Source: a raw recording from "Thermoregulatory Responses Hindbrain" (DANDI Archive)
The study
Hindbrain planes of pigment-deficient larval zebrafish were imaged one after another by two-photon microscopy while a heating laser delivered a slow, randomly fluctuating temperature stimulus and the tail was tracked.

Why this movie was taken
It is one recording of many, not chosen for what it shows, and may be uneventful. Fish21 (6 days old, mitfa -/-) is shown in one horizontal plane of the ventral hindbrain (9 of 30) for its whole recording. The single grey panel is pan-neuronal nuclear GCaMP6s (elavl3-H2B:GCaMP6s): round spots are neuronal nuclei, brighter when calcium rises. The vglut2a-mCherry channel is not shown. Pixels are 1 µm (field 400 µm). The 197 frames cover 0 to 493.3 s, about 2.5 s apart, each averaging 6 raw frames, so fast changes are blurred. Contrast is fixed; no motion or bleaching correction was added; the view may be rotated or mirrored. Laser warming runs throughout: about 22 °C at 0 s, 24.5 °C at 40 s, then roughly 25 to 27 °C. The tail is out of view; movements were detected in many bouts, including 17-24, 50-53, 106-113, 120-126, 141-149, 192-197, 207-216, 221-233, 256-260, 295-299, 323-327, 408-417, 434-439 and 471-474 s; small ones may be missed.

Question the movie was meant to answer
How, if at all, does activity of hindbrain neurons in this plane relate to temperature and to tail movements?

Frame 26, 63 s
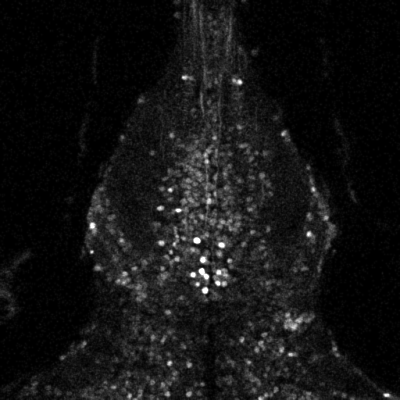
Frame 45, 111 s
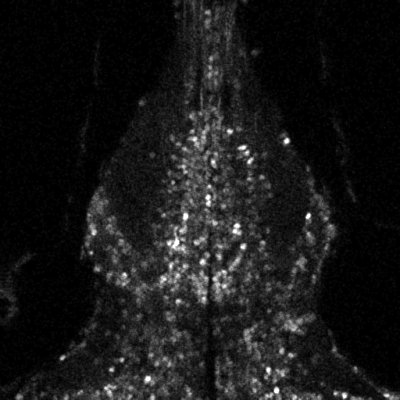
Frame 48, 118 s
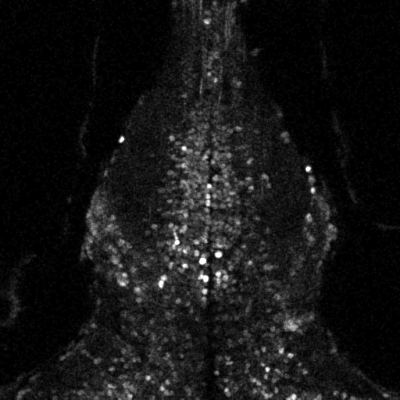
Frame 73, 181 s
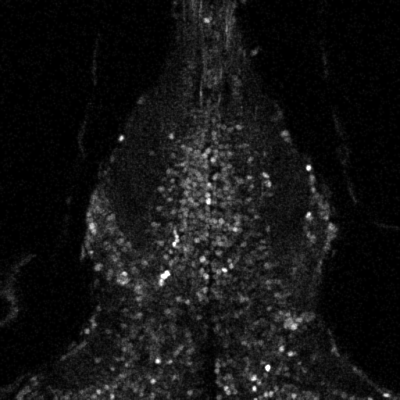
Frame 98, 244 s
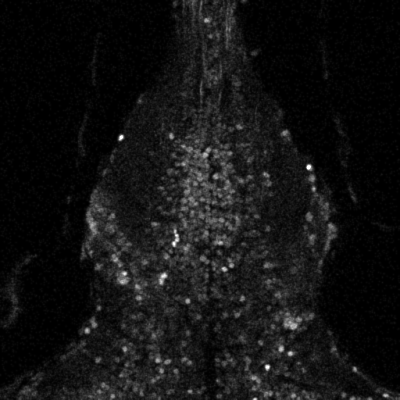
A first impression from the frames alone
A single symmetric caudal pair brightens with the distant rostral midline cluster. At 63 s one nucleus on each side stands out about five-fold against quiet neighbours. The same pair is visible at 126 and 141 s, again with the rostral cluster and without the wide population. Symmetry, repetition and isolation suggest one identifiable bilateral cell type that shares input with, or is driven by, the rostral group. That link is inference.

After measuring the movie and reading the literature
Mirror-image rear cells flash with midline group
In one young zebrafish, a tiny mirror-image group of cells near the spinal cord brightens at the same time as a midline group about 190 µm away, often around weaker tail movements, for reasons this recording cannot settle.

Three things cannot be tested here and limit every claim: cell type and connection, the kind and vigour of movement, and repetition in a matching plane of another fish.

What is seen is real. Two mirror-placed nuclei near the descending fibres at the cord end of the hindbrain reach about six times resting brightness at 63 s and brighten again at 126 and 141 s among quiet neighbours. Each has a dimmer partner, so this is a small doublet per side. The sides move together (r=0.91), with 19 peaks.

The rostral link holds for part of the cluster. Away from the first large event and at good focus, 12 of 19 rostral sites exceed r=0.5 and 7 do not. There is no measurable lag at 2.5 s and the link survives removal of local image, focus and wide-population signals. Nearby caudal spots have a median correlation of 0.06. Because each frame averages six raw frames and no motion correction was applied, averaging could hide order and make separate bursts look simultaneous; it cannot choose these nuclei over their neighbours. Plane shift did inflate the 63 s peak, which falls too fast for nuclear calcium.

The best reading is a shared motor-related drive. Fifteen of 19 peaks lie within 5 s of a detected movement, against 11.5 by chance (p=0.03). Four do not, and brief movements away from strong bouts show no rise.

A tempting extra claim is that the pair is silent in strong bouts. It is below its median in 8 of 8. These bouts were picked after seeing traces, focus is poorer in them, and a surround subtraction deepens the dip: without it the difference is p=0.07. At the first refocused frame the pair is already above median in 6 of 8, so activity hidden during the bout is not excluded. A clear peak follows 6 of 8 strong bouts within 15 s, but later small movements fall in the same window, so delay and movement cannot be separated. Temperature explains none of it.

No match appeared in 0 of 5 other movies, where planes differ. The source paper describes behaviour cells as populations, with no such pair in the passages read. The nearest opened paper shows sparse symmetric reticulospinal modules in some movements; what remains new is this caudal group and its rostral partners, in one animal.

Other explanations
1) Plane shift: inflates 60-63 s and can hide the pair in strong bouts (focus 0.83-0.91). It does not explain selective brightening at good focus, and three landmark nuclei lose only about 5-12% in wide-signal frames. As main cause of the co-activity: about 8%. 2) Delayed activity after strong bouts: raised 5-15 s later (0.104 vs 0.048, p=0.016), with a clear peak (>=0.08) after 6 of 8 (none after 17-24 and 323-327 s). Without frames near brief detections and other bouts the rise is gone (0.025, 12 frames), but those later movements and a true delay are confounded; about 20%. 3) Unrecorded jaw, gill, fin or eye action, for example facial motor neurons, whose spontaneous calcium events in r6 are published (PMC8265374); about 25%, not testable here. 4) Slow-swim MCoD-like neurons (PMC8921517), very ventral, active in slow swimming; identity and vigour unmeasured; about 10%. 5) Temperature: inside null; about 3%. Readings 2-4 can overlap with shared motor-related drive.

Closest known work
All opened in passages. Nearest: PMC7618495, reticulospinal imaging with sparse modules for J-turns, minimal ventral recruitment and strong symmetric activity of paired RoM2r cells; same kind (small symmetric set used in some movements), but rostral identified cells and visual hunting. Left as new: a bilateral group at the hindbrain-cord border co-active with rostral midline nuclei, in one fish. PMC8921517: MCoD neurons, very ventral in cord, active in slow swimming; no rostral link tested. PMC8265374: facial motor neuron calcium events in r6 and jaw movement; no caudal pair. PMC6134141: medial glycinergic stripe locked to swimming. PMC10006170: body-bend posture circuit via nMLF. PMC10883660: inferior olive visual responses. PMC10310322: source paper, population maps only. None of the passages read shows this pair.

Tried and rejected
Temperature. Pure focus artefact for the co-activity. A post-bout cell search over six movies: counts within the null in five, above it in one dorsal movie (6 vs null 95% of 1); in the main movie 14 units against a null 95% of 29, so no general post-bout class, although the pair ranked 4th and 5th. Fish39 pair. My earlier argument that the pair stays dark after refocusing was withdrawn: it is above median in 6 of 8 first refocused frames. Searches for post-swim, respiratory, hypobranchial, olivary and postural cells gave no match.

